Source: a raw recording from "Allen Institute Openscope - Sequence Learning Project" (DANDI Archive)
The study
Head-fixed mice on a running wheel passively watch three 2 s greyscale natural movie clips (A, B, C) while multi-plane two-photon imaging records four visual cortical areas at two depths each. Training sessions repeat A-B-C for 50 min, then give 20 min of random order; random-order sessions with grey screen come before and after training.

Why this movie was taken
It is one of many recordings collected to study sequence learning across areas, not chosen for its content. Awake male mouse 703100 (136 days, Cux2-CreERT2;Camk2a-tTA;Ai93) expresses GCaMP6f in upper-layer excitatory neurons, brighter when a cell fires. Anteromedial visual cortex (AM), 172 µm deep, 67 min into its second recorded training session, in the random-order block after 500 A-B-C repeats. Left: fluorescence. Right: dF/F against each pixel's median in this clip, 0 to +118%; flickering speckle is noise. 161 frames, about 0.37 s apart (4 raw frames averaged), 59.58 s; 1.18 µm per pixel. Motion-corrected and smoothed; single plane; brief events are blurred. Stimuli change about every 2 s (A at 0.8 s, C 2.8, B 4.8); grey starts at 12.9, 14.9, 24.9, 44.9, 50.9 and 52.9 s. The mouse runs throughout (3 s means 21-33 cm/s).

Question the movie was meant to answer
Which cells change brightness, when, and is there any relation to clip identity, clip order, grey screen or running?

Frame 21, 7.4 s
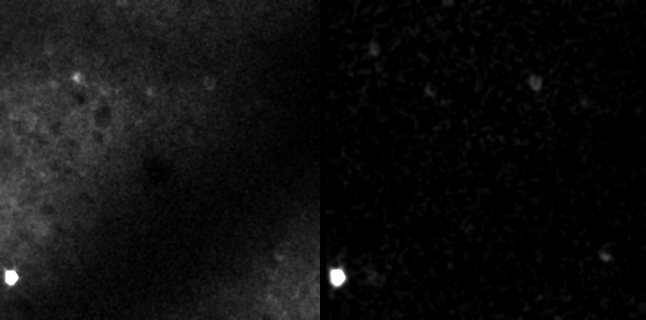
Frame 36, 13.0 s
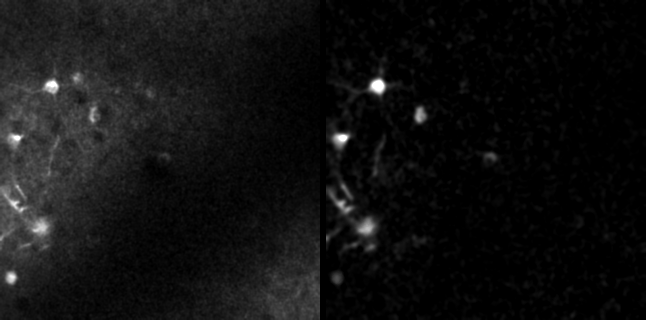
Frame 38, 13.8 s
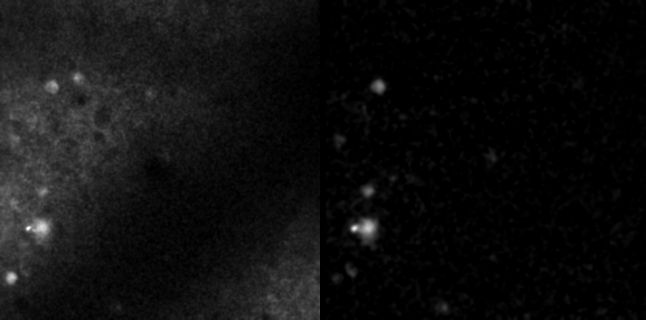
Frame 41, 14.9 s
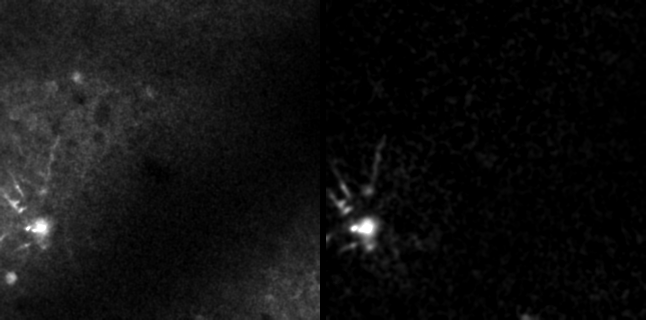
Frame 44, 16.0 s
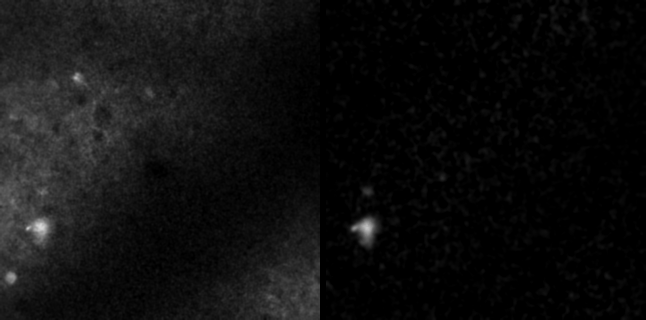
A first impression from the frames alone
A thin process lights about 0.6-0.8 s into clip C, ahead of the bottom-edge neuron's burst, in two C clips far apart. Seen: at 3.4 s a straight oblique process is faintly raised while neither nearby soma is bright. At 47.7 s raised thin structure occupies the same place, again with the bottom-edge soma near its median. By the notes, C began at 2.8 and 46.9 s, and the bottom-edge neuron burst at 4.1-4.5 s and from 48.0-48.4 s. The notes linked only the 47.7 s structure to that burst, not the earlier match. Inference: it could be that neuron's own dendrite receiving clip-locked input before the soma fires, or an axon or dendrite of another C-tuned cell. This neuron fires late in some C clips and skips others, so the process might show whether failure arises before the soma or at it. Two weak events make this tentative.

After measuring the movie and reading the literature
A thin nerve process that flashes four times
A thin nerve process of an unidentified cell flashed briefly four times in one minute, three times about half to three-quarters of a second into film clip C and once at a similar delay into a grey screen, and it probably does not belong to the nearby bright neuron it was thought to feed.

Two decisive tests could not be run: raw-rate alignment to every C onset, and tracing the process through depth. What follows concerns one process, in one minute of one mouse.

The thin process is real. A line ROI fitted only to the 3.35 s event picks out three more frames of 161: 11.54, 25.69 and 47.66 s, at z 7.1, 7.6 and 6.4 against 3.8 for the next frame. None of 149 same-shaped lines elsewhere exceeds 4.5 in those frames, and the image neither moved nor lost focus. Each event fills about one frame. Averaging four raw frames could blur timing and hide a shorter lead or lag, and the single plane hides the soma; neither would create a straight line at the same pixels four times. The dF/F display was not used for the measurement.

Three of four events fall 0.55-0.76 s into clip C; the fourth, missed before, falls 0.79 s into grey. Only 3 of 8 C clips show one. With the choice of clip and window allowed for, chance is 0.035 (random frames) to 0.16 (circular shift), so C-locking is not established. The same field a week later gives 0 of 6 C clips, although the process may lie outside that plane.

The proposed link to the bottom-edge neuron is not supported. In its burst frames a branch about 10 px away lights and the strand stays at background (0.006 against 0.063 in its own events). The strand is silent at 8 of 8 somatic rises, only 2 of 4 strand events precede a rise, and two late-C bursts have none. The limit is that only 3 of those 8 rises lit the control branch detectably, and that ROI also responds to the blurred body. A weaker parallel strand ends near the soma and is unassigned. So the lead in two clips cannot show where that neuron's failures arise.

The simplest account is a process of another labelled cell with its soma out of view (inference). The blurred body is silent in the strand at 7 of 8 rises, but one strand event precedes its rise by a frame and halo biases the measure.

The nearest opened work finds that branch transients mostly reflect whole-cell events (PMC6821494) and that movie responses in V1 somata are sparse and variable (PMC8397750); this is one more instance. A post hoc pattern, C after A in 2 of 2, after B in 0 of 2, and the one B-to-grey lit, suggests mismatch with trained order, but the later movie's one B-to-grey did not light. Omission-timed activity is known in V1 L2/3 (PMC10849505). The record reports nothing here and no paper was found.

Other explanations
1) The bottom neuron's own dendrite receiving input before its soma fires: about 0.07. For: f10 and f129 precede bursts; the weak second strand ends near that soma and may overlap its dendrite; 5 of 8 bursts light no detectable branch, so silence there says little. Against: different course, silent in the 3 of 8 bursts that do light a branch, 2 of 4 events without a burst. 2) Dendrite of the blurred body: about 0.1. For: the strand ends near it and one of four events (f70) comes one frame before a body rise (f71, where the strand still reads 2.6). Against: strand z is -3.7 to -0.5 at the other 7 of 8 body rises and correlation is -0.20, though halo in the flanks biases these downward. 3) Ghost from the simultaneously imaged second plane: about 0.07, inference, not testable here. 4) Noise, motion or display: <0.02. 5) Local dendritic event independent of its own soma: about 0.05, soma unseen, not testable. 6) Activity unrelated to clip C: about 0.6 for the timing.

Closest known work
Nearest, opened: PMC6821494, awake mouse pyramidal dendrites; most dendritic transients coincide with global events, isolated branch events are rare. Same: branch-scale transients in vivo. Differs: tactile task with soma imaged; here the soma is unknown. Left as new: only this one process and its four event times. PMC8397750 (opened): V1 L2/3 respond to repeated natural movies in sparse, precisely timed episodes with unstable gain. Same: brief movie events, changing over days. Differs: V1 somata, long movies. PMC10849505 (opened): trained image sequences in V1 L2/3 raise activity at an omission, substitutions do not. Same: trained order. Differs: V1 somata, held images. PMC10860604 (opened): Cux2 GCaMP6f, pattern-violation signals in somata and distal apical dendrites over days. Differs: V1, Gabors, layer 1 dendrites. PMC6974354 (abstract only): L5 tuft signals highly coupled to soma. PMC12094227 (abstract only): omission gave no discernible spiking in visual cortex.

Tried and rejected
Upper end of the strand as ROI: contaminated by the blurred body's halo at f37-44, replaced by the lower segment. First positive control, a hand-placed branch of the bottom neuron with near flanks, failed (z near 0 at bursts); a fit on f131 with held-out bursts worked at 2 further rises (f26, f89; f27 4.6), but also responds to the blurred body. The narrow C+0.4-0.95 s test (0.006) is withdrawn as evidence because the window was chosen from the data; the searched version gives 0.035-0.16. Motion and focus rejected. Running not tested: only 3 s means exist.

